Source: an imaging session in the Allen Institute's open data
# First the change, then the picture: a slow handover in the visual cortex of a running mouse

When one still pattern replaced another in front of this mouse, its primary visual cortex (V1) answered twice. One set of neurons fired at once, and what drove them was the particular step from the old pattern to the new. As they faded, another set climbed over about four seconds to a plateau and stayed there for as long as the pattern remained. The first group reported what had just happened, and the second what was now on the screen.

The mouse added an experiment of its own. It caught almost every change for 13 minutes, quit from one trial to the next, and went on running for most of the hour. The average size of V1's first response did not change when the mouse lost interest. Standing still weakened that response, and a brief pause in running halved the plateau.

## The circuit and the task

Signals from the retina reach V1 through the thalamus. They arrive mainly in layer 4 and pass up to layers 2 and 3, while the sparse inhibitory cells of layer 1 sit among inputs from distant brain areas. Many V1 neurons prefer edges of one orientation, and some also require light and dark to fall in exactly the right places.

This Allen Institute session followed 3,897 neurons in a female mouse nearly five months old, head-fixed on a running disc. They lay in eight planes, 45 to 320 µm deep, under one patch of cortex 400 µm wide, and were imaged about 9.5 times a second. Excitatory and inhibitory neurons alike carried the calcium indicator jGCaMP8s, tethered to ribosomes to keep it in cell bodies. Activity is given as ΔF/F, the percentage rise in a cell's fluorescence over its baseline.

The mouse was at an early stage of training in change detection. A motionless striped pattern, a grating, stayed on the screen for a median of 8.6 seconds and then turned by 90 degrees, with no blank in between. A lick within a second earned water. There were 371 changes among four gratings, two vertical and two horizontal. The members of each pair differ by a half turn, which I take to swap their black and white stripes, so I call each the other's negative. Screen timing agreed with a light sensor to about a millisecond. No pupil or eye measurements were available.

## One population hands over to another

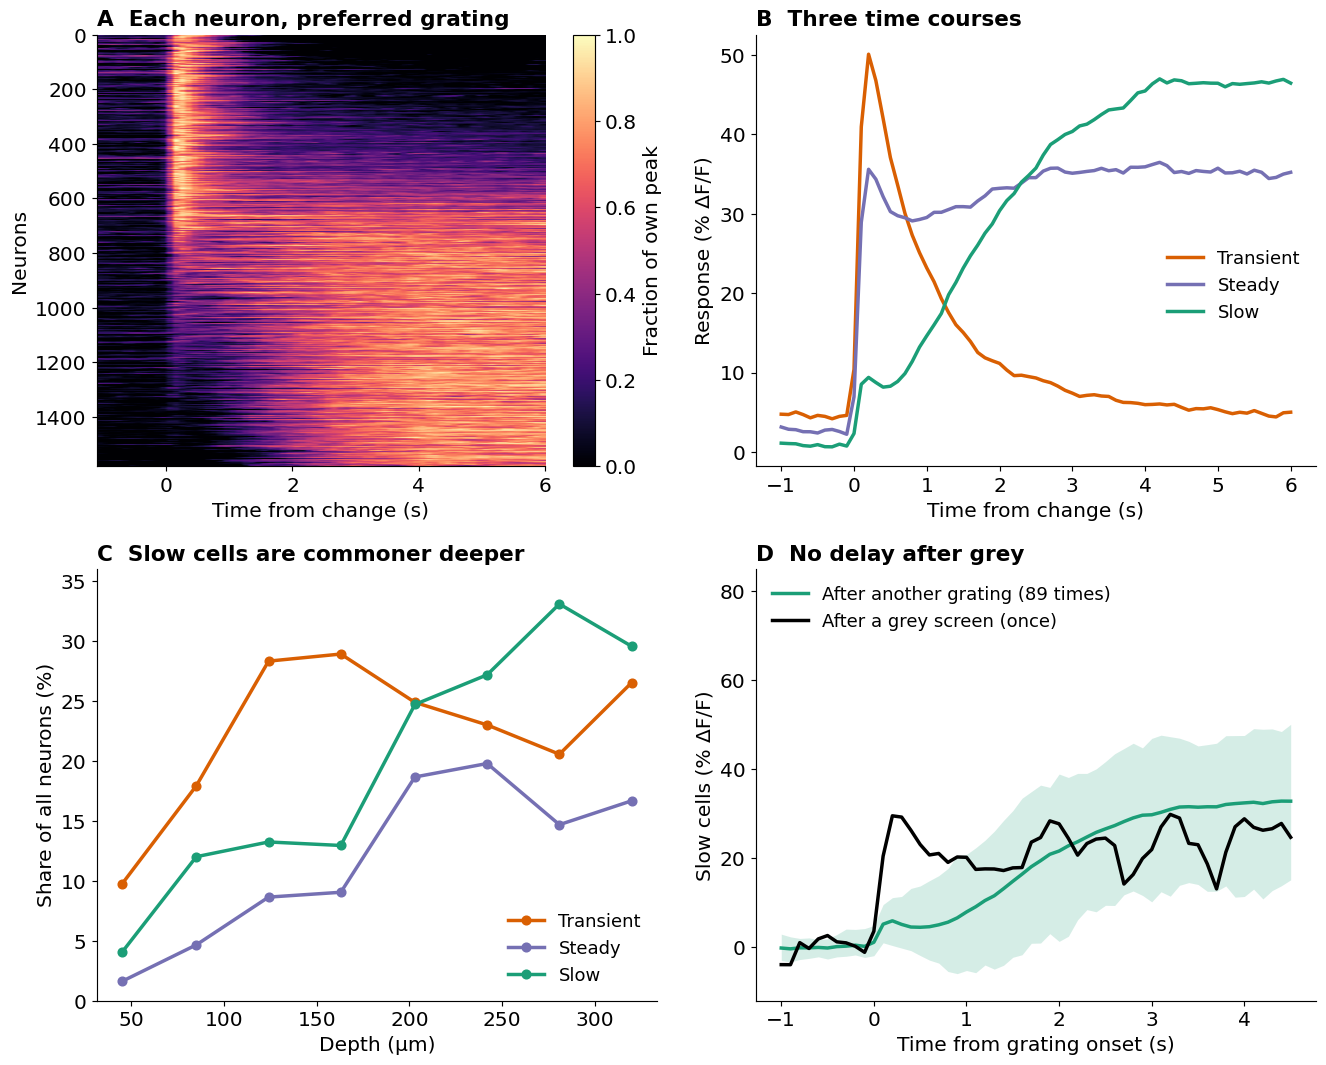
While the mouse ran past changes without licking, 57% of neurons responded strongly to at least one grating (panels A and B show cells found in half of the trials and measured in the other half). Transient cells, 24% of all neurons, were at least twice as active in the first half second as three to five seconds later. Slow cells, 21%, were the reverse. Steady cells, 13%, lay between. These are divisions of a continuum, but its ends were dependable: of 868 cells that ranked as transient or slow in both halves of the trials, only 16 changed sides.

Transient cells peaked at 50% ΔF/F after 0.2 seconds and had lost half of that by about one second. Slow cells took 1.5 seconds to get halfway to their plateau of 46%. They did not then tire. In the 11 long displays that could be followed for 15 to 20 seconds, they were on average at least as active at the end as at four seconds.

The plateau was very selective. Slow cells averaged 44% for their preferred grating and 0.5% for its negative, which has the same orientation. They therefore signal where the light and dark stripes lie. Average activity conceals all this: it was 7.5% just before a change and 7.3% a few seconds after, although different cells were supplying it.

A sluggish indicator cannot explain the climb, because the same cells fell halfway back within 0.3 seconds when their grating left. Nor can stray light from surrounding tissue, which rose by less than a thirtieth as much as the cell bodies. The climb also appeared on rewarded trials, after a deeper initial dip.

Slow cells made up 13% of neurons at 85–163 µm and 28% at 203–320 µm, whereas transient cells made up about a quarter in both ranges (panel C). Deeper cells were more often responsive altogether, and among responsive cells the slow share rose less steeply, from 27% to 39%. The deepest planes probably reach layer 4, though layers were not confirmed. A sustained thalamic input, strongest where it enters the cortex, would fit this gradient.

## Transient cells report the step between two pictures

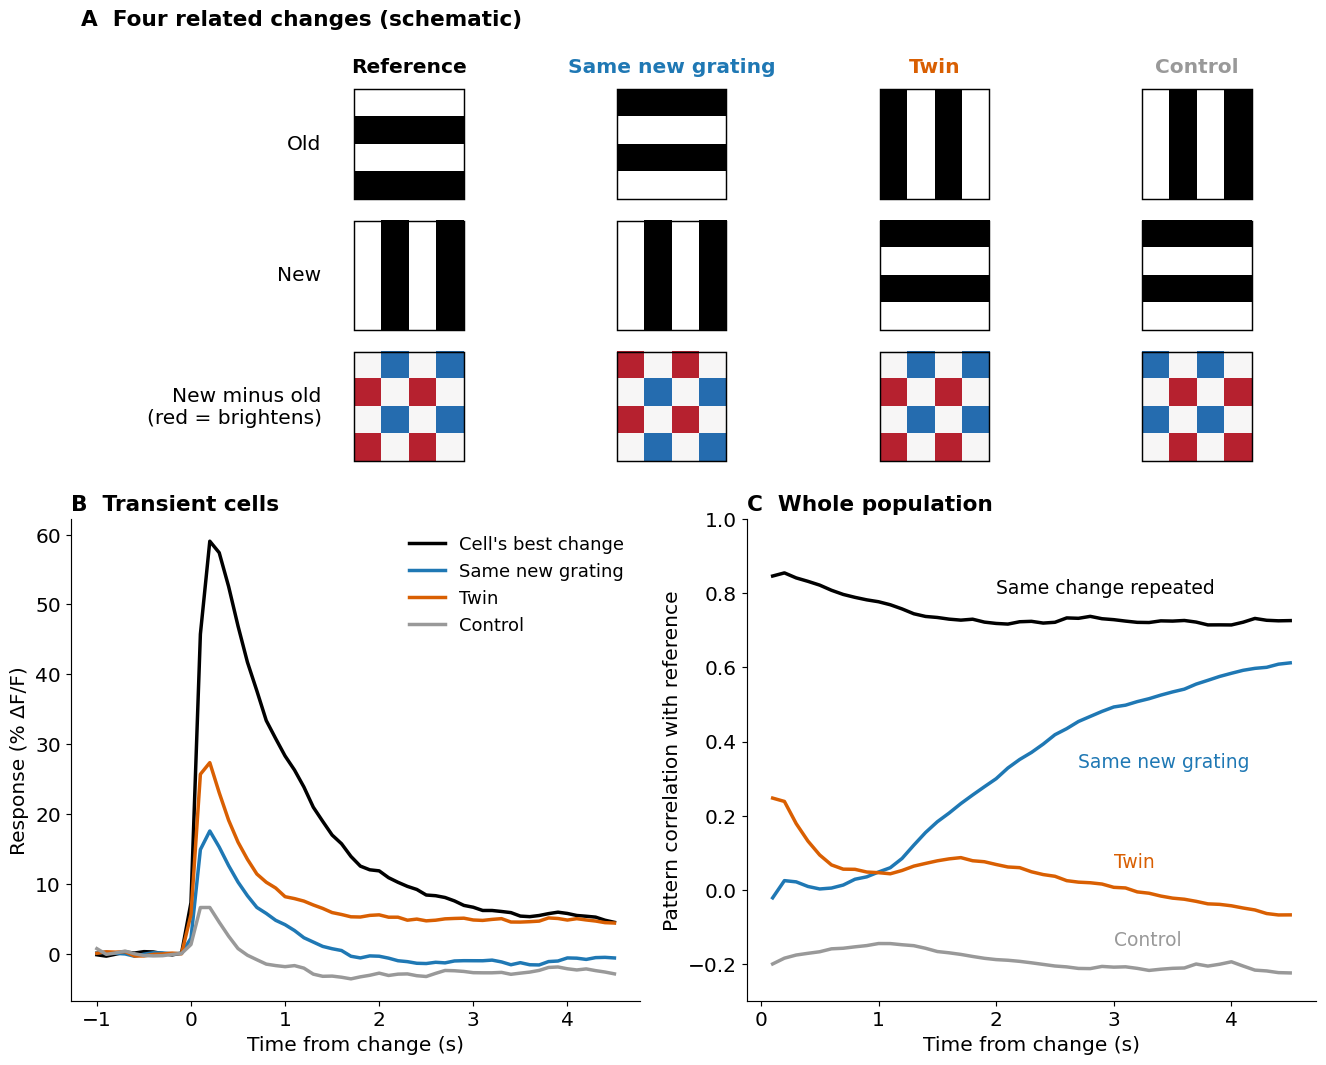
Each grating could follow either of two others, giving eight possible changes. A cell that reports only the new grating should not care which one came before. Transient cells cared a great deal. Over the first half second they gave 52% ΔF/F to their best change, but only 14% when the same new grating followed the other predecessor (panel B). About 70% of them showed at least a twofold difference. Leftover calcium was not the cause, since cells that were equally active under all four old gratings behaved the same way.

The stimulus set allows a sharper test. Every change has a twin that shares neither its old nor its new grating, yet brightens and darkens the same patches of screen (panel A). Transient cells gave 22% to the twin of their best change, even though it ended on the other orientation. A control change, ending on the same grating as the twin but altering the other patches of screen, gave 4%. Changes that altered the same patches with brightening and darkening reversed gave less than 2%.

The whole population showed the handover, once the response common to all changes was set aside (panel C). At 0.2 seconds, the pattern of activity correlated at 0.86 with repeats of the same change, 0.24 with its twin, and only 0.02 with the other route to the same new grating. The control, which marks the level for unrelated changes, gave about −0.2 throughout. After one second the order reversed, and by four seconds the two routes to the same grating correlated at 0.58 while the twins had fallen to −0.04.

The early response thus leans towards new minus old, probably because retinal and thalamic neurons adapt to local brightness and fire when it steps. It is not a pure subtraction, since the twin evoked less than half the best response. A similar sequence is known in anaesthetised ferrets, where visual cortex represents the difference between successive images before the current one (Eriksson and colleagues, 2010). There, with spikes recorded and images lasting a quarter of a second, the switch took 90 milliseconds. Here, with slower calcium signals and images lasting many seconds, it took about ten times longer.

## The old picture may be what holds slow cells back

Slow cells are able to respond quickly. The first grating of the session followed a grey screen, and the 228 slow cells that preferred it rose by 26% ΔF/F in the first half second (panel D of the first figure). On the 89 later occasions when it replaced another grating, they rose by 5% on average and never by more than 14%. Slow cells preferring other gratings did not rise at that first onset, so this was not a general startle.

My guess is that one mechanism lies behind both populations. After seconds of exposure, the early visual pathway carries a negative afterimage of the old grating. Added to the new grating, it makes a checkerboard. That checkerboard would drive the transient cells and suppress cells tuned to clean stripes, which would be released as it faded.

The evidence is thin. The onset from grey happened once, and longer exposure to the old grating did not clearly lengthen the delay. The single return to grey gave only a hint of an afterimage: slow cells preferring the vanished grating's negative briefly reached 11%, against 3% or less for those preferring the other orientation. Local inhibition is another candidate: mouse V1 contains cells whose responses decline over seconds and others whose responses grow, depending on their balance of input from parvalbumin and somatostatin interneurons (Heintz and colleagues, 2022).

## The mouse quits, and V1 goes on detecting every change

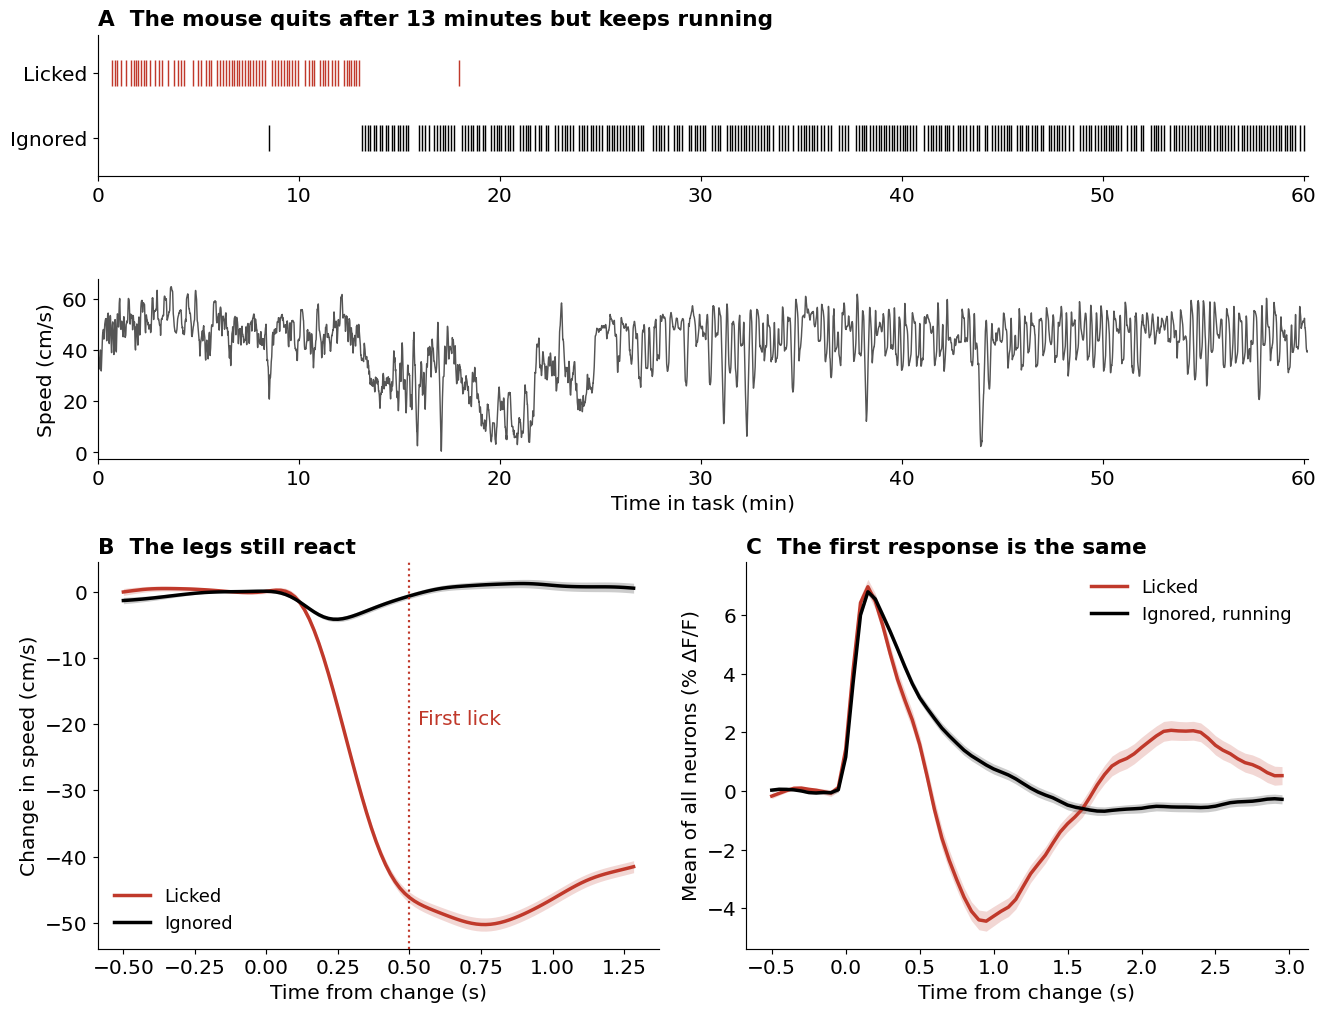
In the first 13 minutes the mouse licked for 73 of 74 scored changes and for none of 8 sham changes, though it cut 15 other trials short by licking early. Afterwards it licked for 1 of 292 (panel A). It had received about half a millilitre of water, and its reaction time had lengthened from 0.42 to 0.52 seconds, so waning thirst is a plausible cause. It was not drowsing. After twelve minutes of halting movement, it settled back to about 50 cm/s.

That makes it possible to compare working and not working at similar running speeds. The first response, averaged over all neurons, was 6.1% ΔF/F on licked changes and 6.0% on 184 changes ignored while running (panel C). The data exclude a difference of more than about a tenth. There was no step at the moment of quitting either.

Few neurons were needed to read the event. On held-out trials, 30 randomly chosen cells distinguished a change from no change 88% of the time within a quarter of a second, whether the mouse licked or ran on. A hundred cells reached 97–98%, and the full population made virtually no errors. Because each step evokes its own pattern, this first burst also revealed which of the four gratings had arrived, 74% of the time from 30 cells and 89% from 100. Four seconds later the figures were only a little higher, 80% and 93%.

The unchanged average does hide differences between depths. Most planes differed by up to about a quarter in either direction, and at 45 µm, in or next to layer 1, the response was 4.0% during work and 2.6% afterwards. Those cells could be receiving a signal about the task. But the difference was uncertain among the trials nearest to quitting, so gradual habituation could also explain it. On the whole, the failure to lick seems to arise in circuits that decide what a change is worth, beyond these layers of V1.

## The legs answer before the tongue

The lick came at a median of 0.50 seconds, but it was not the mouse's first act. The wheel began to slow about 0.13 seconds after the change, and the mouse had shed some 45 cm/s by the time its tongue touched the spout (panel B). Activity just before a lick therefore belongs to an animal that is already responding.

About 3% of neurons were more active just before licks than at the same moment on ignored changes, and 5% were less active. Only 8 and 32 cells, respectively, did so clearly for each of the four gratings. These differences could reflect braking as easily as preparation to lick. Beyond the mouse's gradual slowing, neither the population pattern before the change nor that of the first response predicted reaction time.

A remnant of the braking outlived the licking. Ignored changes slowed the running mouse by 3.7 cm/s, against 0.8 cm/s at random moments, and the dip began at about the same time as full braking had. It shrank from 7 cm/s soon after quitting to 2 cm/s near the end. So the change still reached the motor system. The dip could be an innate reaction to a sudden visual event, or a learned stop that the mouse no longer completed.

## A pause in running halves the held picture

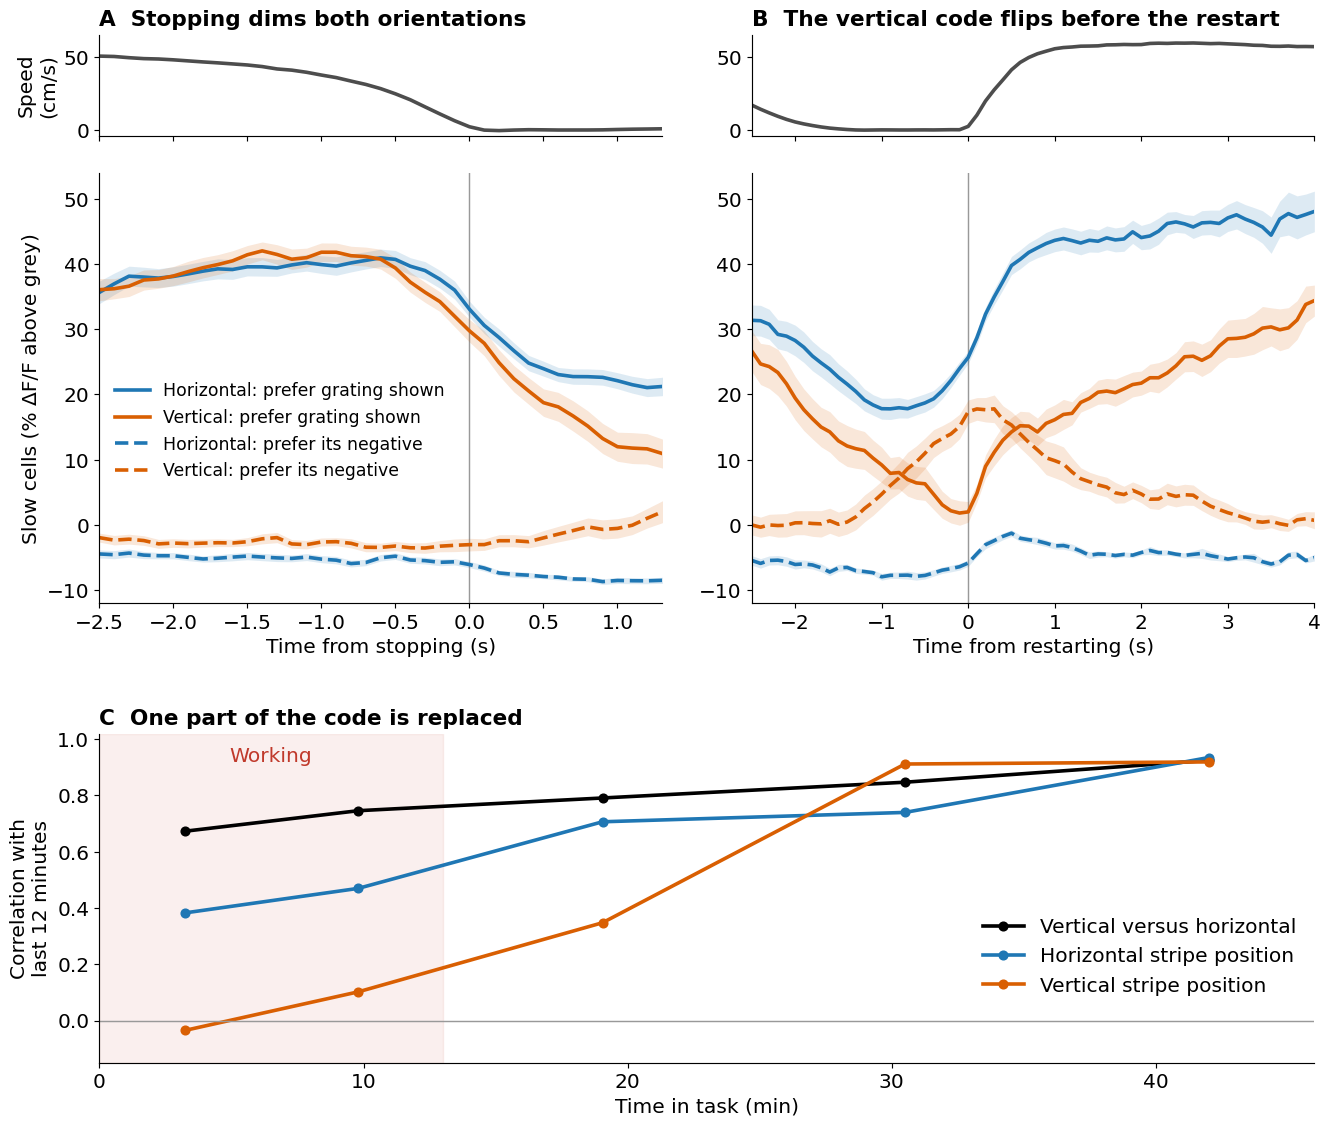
Once steady running had resumed, the mouse often stopped for about two seconds and then set off again. In 57 such pauses, well clear of any change, the slow cells representing the current grating fell from 40% to 19% ΔF/F (panel A). They fell in every pause, although the screen stayed the same. Across the population, 36% of neurons were reliably suppressed and 8% were activated. Suppression was commonest at 242 µm, where it affected 54%. Changes that arrived after at least a second of stillness also evoked a smaller first response, 3.2% against 6.0%. Much of that loss came from the halting spell after quitting; in the later, brief pauses it was only about a quarter.

Movement of the brain is unlikely to be the main cause, because slow cells that were being driven lost five times as much raw fluorescence as those that were not. Average activity began to recover about half a second before the wheel moved, and was already rising ahead of 43 of 51 restarts. That suggests a change in brain state, or in posture, that precedes the steps themselves.

Under vertical stripes something more happened (panel B). The cells preferring the grating on the screen kept falling, to 2% just before the restart, while those preferring its negative rose to 14%. The negative's cells took the lead in 16 of 20 pauses under vertical stripes and in none of 31 under horizontal ones. The eye probably moves sideways during a pause, which would shift vertical stripes across each cell's receptive field but slide horizontal stripes along their own length. Such a shift cannot explain the whole dimming, since the horizontal plateau also fell, from 39% to 23%.

Other work shows that running makes V1 responses more sustained (Horrocks and colleagues, 2024) and recruits several classes of interneuron (Pakan and colleagues, 2016). This mouse ran for 89% of the session, which may be why its plateaus were so prominent.

Stopping may also explain much of what looks like a reward signal. About a second after a rewarded change, when the mouse had braked to drink, mean activity fell from 8.2% to 4.6%. Unrewarded pauses produced nearly the same fall, from 7.3% to 4.2%, and tended to affect the same cells (correlation 0.45). The match is partial, so a contribution from licking or water remains possible.

## The code for vertical stripes is replaced in mid-session

The cells that distinguished one vertical grating from its negative late in the hour were largely not those that had done so at the start (panel C). The early and late patterns correlated at 0.02, although each was reliable in its own period (0.79 early and 0.91 late). The corresponding value was 0.45 for the horizontal pair and 0.72 for orientation itself. A readout learned late in the session told vertical from horizontal on every early trial and separated the horizontal pair 95% of the time. On the vertical pair it managed 62%, close to chance.

The new pattern settled at about 25 minutes, as steady running resumed. Loss of focus is an unlikely cause, since the planes drifted by at most 1.5 µm and the other distinctions survived.

The simplest explanation is that the eye came to rest in a new position. As in the pauses, a sideways shift would disturb mainly the vertical stripes, and head-fixed mice make their rapid eye movements almost entirely sideways (King and colleagues, 2023). In keeping with this, transient cells occasionally burst with no change on the screen, and the held pattern was altered more across those 24 bursts than across quiet intervals. Without a record of the eye this remains an inference. If it is right, a change of gaze alone can look like a thorough rewriting of a cortical code.

## What this session suggests

In this one mouse, V1 carried two descriptions of the screen on different timescales. The fast one already identified the new grating, but in a form that depended on what had just vanished, and it was the only one fully developed when the mouse braked and licked. The slow one specified the present pattern down to the position of its stripes, largely regardless of what came before, and matured seconds after the decision. Both were strong when the animal ran, and both continued after it stopped working. One session cannot show whether training shaped either, but it suggests that at this stage the mouse could solve the task from the burst of change alone, without recognising a grating at all.

